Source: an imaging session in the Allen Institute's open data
# When the water stopped, the wave in motor cortex came anyway

For half an hour a mouse earned water by activating a single neuron in its motor cortex. Each burst of that cell drew a spout toward its mouth. Each success came with a wave of activity through the surrounding cells, followed by a hush. The wave peaked just as the water flowed, and it looked like a response to reward.

Then, for nearly four minutes, the water was switched off while the neuron kept control of the spout. The mouse noticed, and cut its licking by two thirds. Yet the wave came anyway, and so did the hush. The clearest change came several seconds later, in the next trial, when the controlling neuron was slow to start again. That slowing had begun a little earlier, and it outlasted the return of the water.

In this one session, these cells followed the reach for the spout and the end of an attempt much more closely than its payoff.

## The circuit and the task

Layer 2/3 of motor cortex is a sheet of interconnected neurons that combines sensory input with signals from the thalamus and frontal cortex, and passes the result to the deeper cells that command movement. It is hard to know what any one of its cells contributes to an ordinary action. A brain-computer interface removes that doubt by making one cell the cause of the outcome. In published work with this task, the chosen neuron typically grew more active within tens of trials while most of its neighbours changed little (Daie and colleagues, 2026, a bioRxiv preprint).

Here, 40 cells were followed about 125 micrometres below the surface of primary motor cortex in a head-fixed, four-month-old female mouse. They carried the red calcium indicator jRGECO1a, which brightens when a cell fires, and were probably mostly excitatory. Activity is given below as percent brightness above each cell's baseline. The experimenter picked the cells, apparently with their responses in mind, so the counts are not a census of the layer.

Each trial began with the spout being pulled back and a tone sounding. Whenever the controlling neuron was brighter than a threshold, the spout stepped closer. Nine steps, about 6 millimetres, within ten seconds counted as a success, and the next lick released water. I call that the collecting lick. The next tone followed it by about three seconds. The tongue could sometimes touch the spout from the fifth step on, so the mouse also licked at spouts that had fallen short and gave nothing.

The session had four parts: 27 trials with a high threshold, 202 with a lower one, 21 with the water off, and 82 with the water restored.

## 1. The neuron succeeded without becoming more active

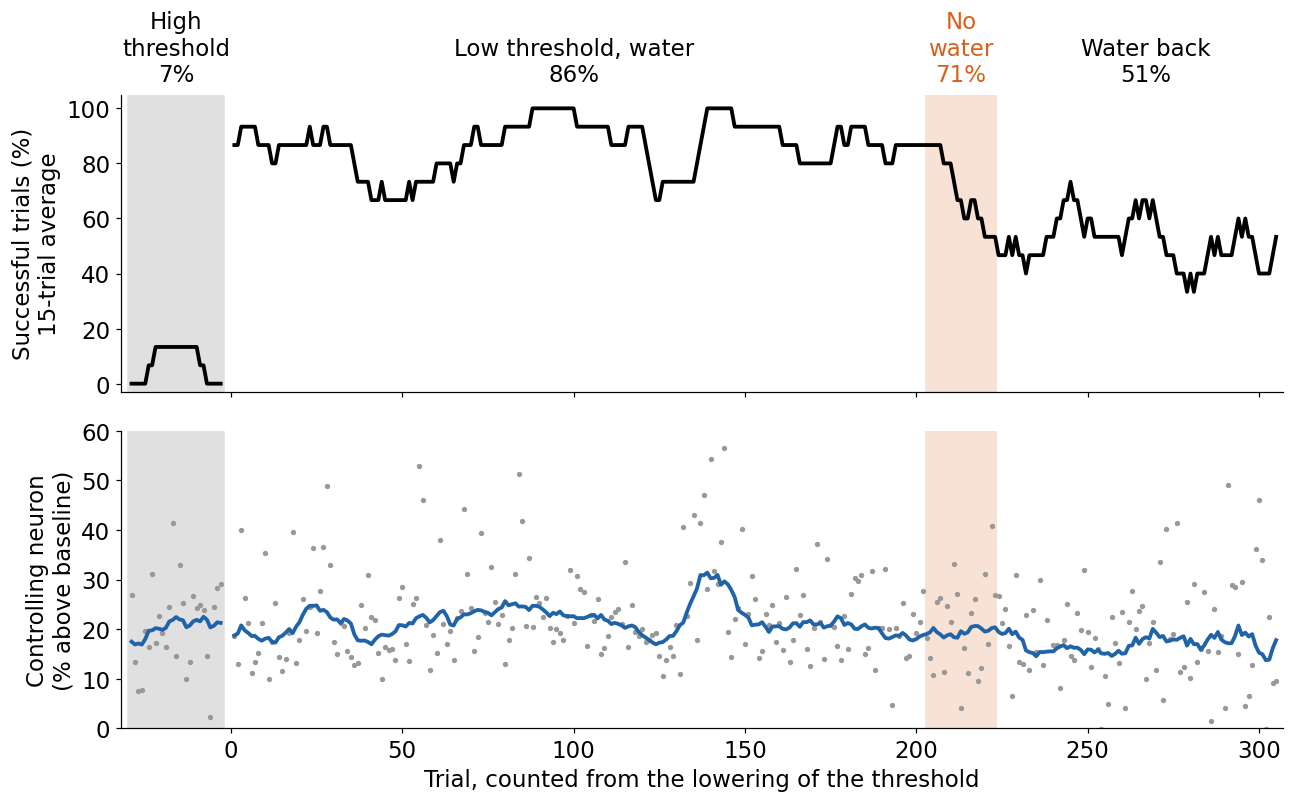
Under the high threshold the mouse succeeded on 2 of 27 trials. The experimenter then lowered the threshold from about 95% to about 55% above the cell's baseline, and made the spout reach full speed sooner. Nine of the next ten trials succeeded, as did 86% over the following half hour.

The jump resembles sudden learning, but the neuron hardly changed. Its mean activity was 20% before and 21% after. Bursts large enough to double its brightness came 4.6 times a minute in both periods. Its activity from the failing period, replayed under the easier rule, would have won roughly 18 to 21 of those 27 trials.

Nor did 174 rewards strengthen it. Its mean activity was 21% over both the first 40 and the last 40 of these easier trials. In the second before the collecting lick it averaged 66% early and 68% late, although the rule itself helps to keep that figure steady.

The easier rule evidently captured bursts that the circuit was already making. One possible reason for the lack of growth is that a cell which already wins six trials in seven is under little pressure to change. What follows therefore describes a circuit using activity it already had.

## 2. A burst leads a sequence that probably runs through the outside world

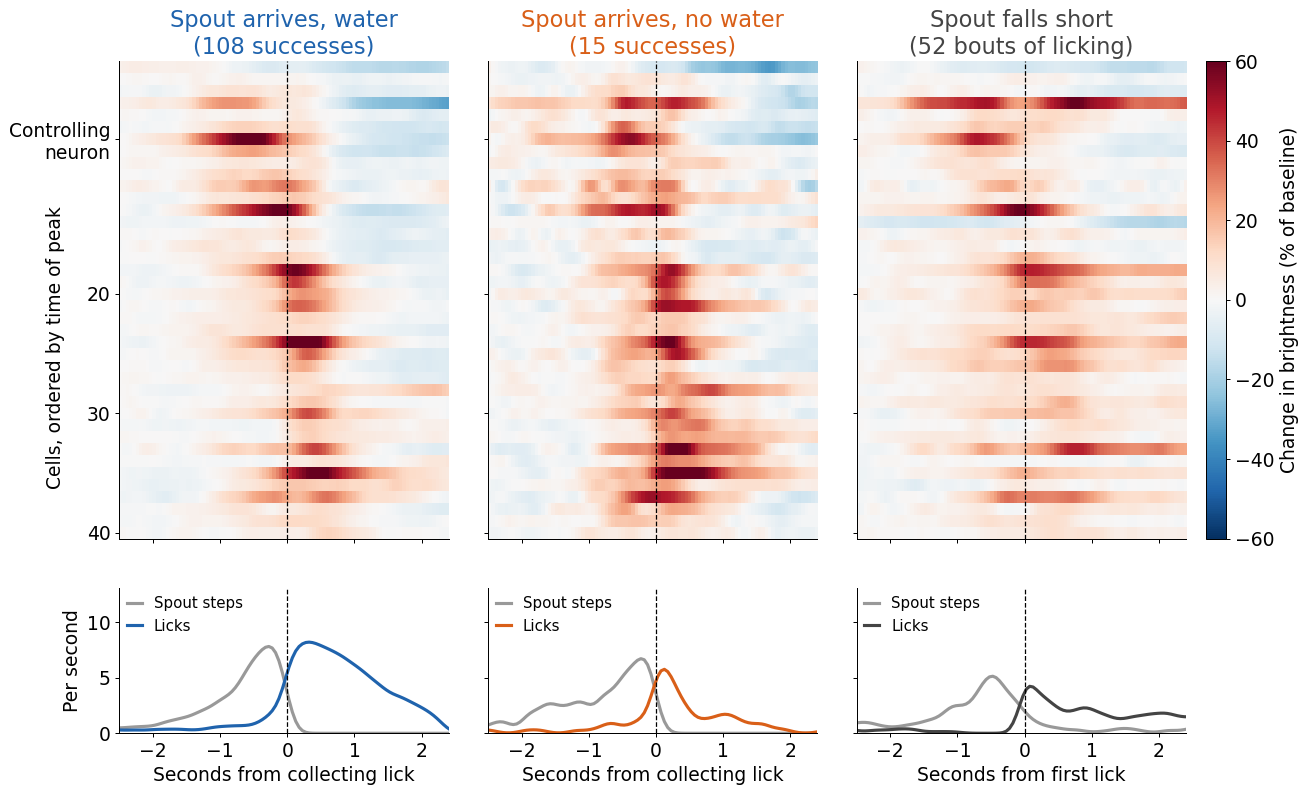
The spout came in a rush. On a typical success, six of the nine steps fell in the last second, and the spout arrived about five seconds after the tone.

Around that moment the cells became active in sequence, shown on the left of the figure for half of the rewarded trials. Sixteen brightened by more than 20% of baseline. Three of them, including the controlling neuron, peaked 0.5 to 0.8 seconds before the collecting lick. The other thirteen, the followers, peaked between 0.1 seconds before it and 0.55 seconds after it. The average order was almost identical in separate halves of the trials (rank correlation 0.98).

One might suppose that the controlling neuron excites the later cells through local synapses. Its smaller bursts argue against that as the main route. When such a burst left the spout out of reach, nine strong followers rose by only 7%. When one brought the spout within reach of the tongue, they rose by 27%, and when it completed the journey, by 29%. The gap remained among bursts of matched size.

The likely chain is that the controlling neuron moves the spout, the mouse senses its approach and reaches for it, and the later cells take part in that reach or report the contact. The followers were brief. They peaked within about half a second of the collecting lick and faded while the mouse was still drinking, which suits the onset of an action better than each stroke of the tongue.

The brain did shift by about 1.7 micrometres as licking began, but the followers were nearly as bright at the few moments when it stayed still (45% against 50%). A brightening of about 15% was also common to most cells, which may include light from surrounding fibres and could explain the weakest responses. Seventeen cells rose clearly above this shared glow.

## 3. The wave needs neither water nor success

With the water off, the neuron still brought the spout home 15 times. The mouse licked a median of 4 times in the two seconds from the collecting lick, against 12 when water came, so it plainly detected the difference.

The wave survived, as the middle of the figure shows. Its pattern across cells and time correlated at 0.83 with the rewarded pattern. Runs of 15 rewarded successes scored 0.85 to 0.93 on the same measure, so the dry wave was only slightly unusual. None of the 40 cells responded significantly less without water, although 15 trials could miss a modest loss.

If anything, the wave grew. In the half second after the lick the cells averaged 35% on dry successes, against 29% on all rewarded ones and 27% on those closest in time. Hardly any run of 15 rewarded successes reached the dry level.

Some neurons in monkey motor cortex are known to fire more when a trial goes unrewarded (Ramkumar and colleagues, 2016, PLoS One), and the excess here could be a relative of that signal. The evidence is weak, however. Dry successes more often began with a fresh bout of licking, which also enlarges the wave. Among such trials the gap shrank to 36% against 32%, and was reliable only against the rewarded trials closest in time. A harder probe of an empty spout would explain it too.

Nor did the spout have to arrive. When the mouse licked at one that had fallen short, shown on the right of the figure, all thirteen followers still responded, rising by 27% on average against 37% on rewarded successes. Conversely, on three dry successes the collecting lick came two to nine seconds after the spout arrived, and the wave waited for it. The followers stood at 20% on arrival and 51% at the lick.

The firm result is that activity timed to reward in these cells was largely produced by something other than the water. The likeliest source is the movement made to meet an approaching spout, although the expectation of water would accompany the same licks.

## 4. The hush does not need water either

About two seconds after the collecting lick, 21 of the 40 cells fell below their earlier level in the trial, while six remained above it. The quietened cells dropped on average from 12% to 5%. The controlling neuron dropped from 16% to 3%.

Drinking is the obvious explanation, since a mouse busy swallowing has stopped working. But on dry successes the same cells fell to 6% and the controlling neuron to 2%, even though licking had largely ended by then.

Licking without success was less effective. After 52 bouts of licking at a spout that had fallen short, these cells stayed at about 12%. That contrast has limits: it was smaller and unreliable late in the session, and the controlling neuron dipped after short attempts too. It was clearest in one of the cells described next.

Arrival alone did not seem to be enough either. On the three dry successes with a late lick, these cells were at 22% nearly two seconds after the spout arrived, and fell to 9% only after the mouse had licked it.

My guess is that the hush reflects the withdrawal of whatever drive sustains the attempt, perhaps from frontal cortex or thalamus, once the tongue finds the spout home and the mouse stops the effort or posture that goes with it. Local inhibition recruited by the wave is another possibility.

## 5. Three cells distinguish arriving from falling short

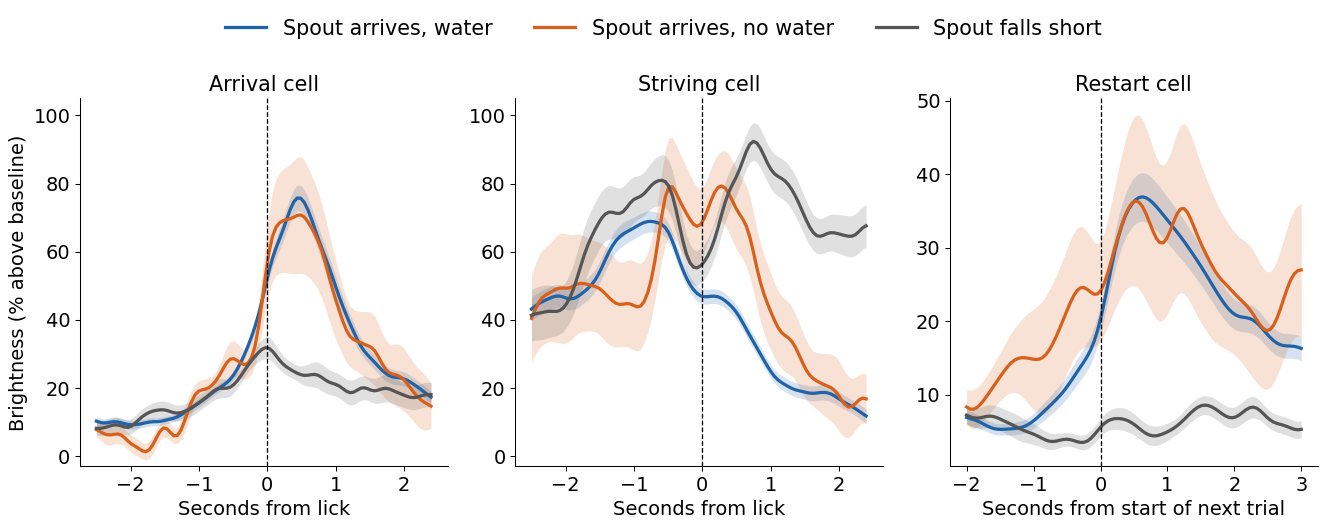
The session offered three outcomes: arrival with water, arrival without water, and a spout that fell short. A cell that signals water should treat the last two alike. Three cells, singled out because they were striking, instead grouped the first two. Their names are only descriptions, and the shading in the figure shows standard errors.

The arrival cell rose by 57% after the collecting lick when water came, and by 57% when it did not. After licks at a spout that had fallen short, it rose by 15%. A few millimetres of spout position mattered much more to this cell than the presence of water. It may be tuned to a particular contact, or to the tongue and jaw movement used for a near target.

The striving cell was the most active of the 40 and behaved in the opposite way. It was active for seconds at a time during an attempt and peaked about 0.2 seconds ahead of the controlling neuron. When a lick found the spout still short, it surged again and was at 67% two seconds later. After a rewarded arrival it was down to 17%, and after a dry arrival to 20%. It switched off on 12 of 15 dry successes but after only 11 of 52 short attempts, a difference that held late in the session.

This cell was not wholly indifferent to water. On dry successes it stayed high through the first half second, as though the attempt went on briefly, before it gave way. It could carry a sustained command to keep trying, or simply follow a sustained movement that the mouse makes while trying.

The restart cell gave a large response as a new trial began after 84 of 231 successes, including 6 of the 15 dry ones, but after only 1 of 73 misses. The tone was the same in every case. After a success, much depended on how long the mouse kept licking. The cell responded on 46 of 72 occasions when licking ran into the last second before the tone, and on 2 of 32 when it had stopped more than two seconds earlier. Its response did not predict how soon the controlling neuron would burst again. It may follow a mouth movement made as the spout is taken away, although it responded after only 1 of 20 misses that ended in licking.

## 6. What changed was how soon the circuit tried again

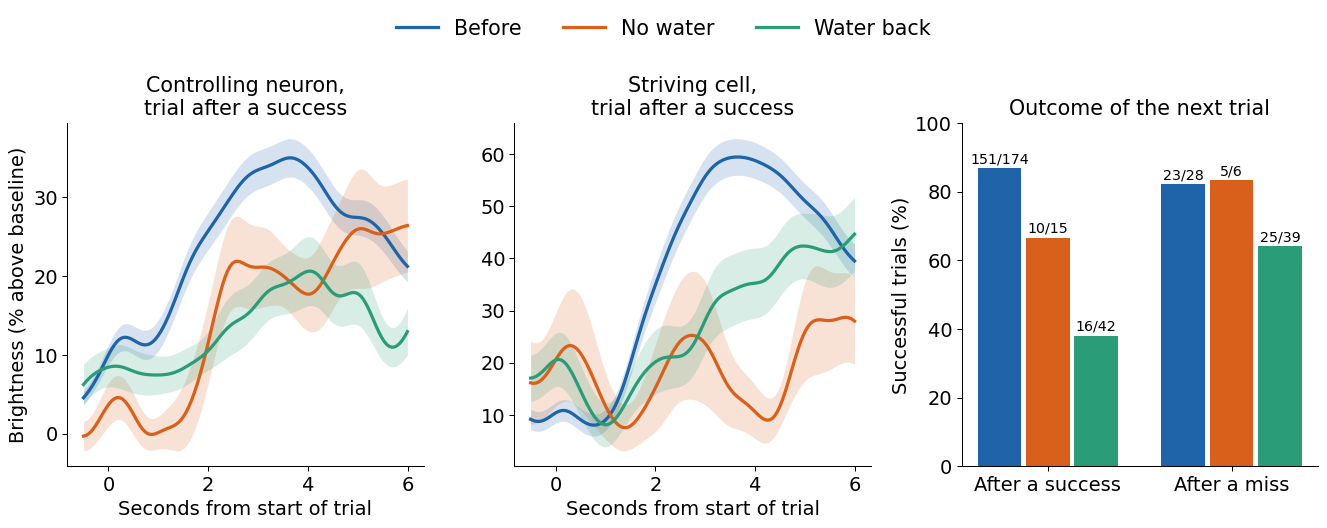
Performance fell during the dry spell and did not recover. The mouse succeeded on 9 of the first 10 dry trials and 6 of the last 11. Over the remaining 14 minutes, with water restored, it succeeded on 51% of trials, against 86% before. A single drop inside the dry spell describes this better than a steady decline through the session.

The controlling neuron could still deliver. With water restored its bursts peaked at 102% on average, against 109% before, but they came about a fifth less often, and later. On trials that followed a success, its first burst had come a median of 3.6 seconds after the tone. During the dry spell it came at 7.0 seconds, and with water restored at 6.8 seconds, which left little of the ten-second allowance. After a miss there was no such slowing: the delay was 4.4 seconds before the dry spell and 3.4 seconds after it.

The striving cell changed more sharply. Two to five seconds into a trial that followed a success, it had averaged 54%, and it held that level through the last 40 trials before the water was cut. It fell to 17% during the dry spell and recovered only to 31%.

Success thus became a handicap for the next trial. Before the dry spell, the mouse won 87% of trials that followed a success and 82% of those that followed a miss. Afterwards it won 38% and 64%.

A plausible reading is that motivation sets how quickly the circuit leaves its hush, while the attempt itself runs much the same once launched. The change was a lasting one, since 42 further rewards did not undo it. Neuromodulators such as dopamine or noradrenaline could set that pace. This mouse had been injected to label its noradrenaline axons, but no signal from them was available, so the idea is untested.

The dry spell also cannot be proved to be the cause. It happened once, late, in a mouse that had already drunk 176 rewards. The delay to the first burst had already risen from 3.2 to 4.7 seconds in the last 40 trials beforehand, which suggests that thirst was waning. The controlling neuron also dimmed by about 4% against a fixed threshold, and this accounts for roughly a fifth to two fifths of the lost successes. Dimming does not readily explain why the slowing was confined to trials after a success, but satiety might.

## 7. The controlling neuron has a few partners, linked partly through the spout

The cells as a whole were loosely coupled. The typical pair correlated at 0.14, or 0.08 once responses to tones, licks and successes were set aside, and the strongest shared pattern held only a fifth of the variation. One cell ran against the crowd, sinking as the wave rose and falling silent after it.

Even so, the other 39 cells together predicted 44% of the controlling neuron's fluctuations in held-out stretches of the recording, or 23% with those task responses set aside. Its three closest partners, the striving cell among them, remained correlated with it at 0.26 to 0.32 beyond their shared timing in the task. The spout was wired to one neuron, but the mouse may have been engaging a small group with common input.

The neuron's correlation with its closest partner rose from 0.22 under the high threshold to 0.44 in the first five minutes of the low one, and then stayed between 0.52 and 0.60. Most of that rise needs no change in the circuit. The partner lagged the controlling neuron by 0.3 seconds and responded mainly when the spout came near, which it now did far more often. An unchanging response to the spout, tones and licks would by itself have raised the correlation from 0.17 to 0.45. The smaller climb after the first five minutes, with the rule fixed, is at most a hint of learning.

## What remains open

The pupil, whiskers and limbs could not be examined, and licks registered only when the tongue touched the spout. Any of these signals could therefore belong to an unseen movement or a change in arousal, which in motor cortex would be no surprise. The comparison without water rests on 15 consecutive successes in one animal, and scattering dry trials through a session would separate disappointment from satiety.

Within those limits, the circuit showed two separable things. A wave accompanied the reach for the spout, and a hush followed the lick that completed an attempt, whether or not it paid. The readiness to begin the next attempt was more fragile, and it was there that most of the performance was lost.

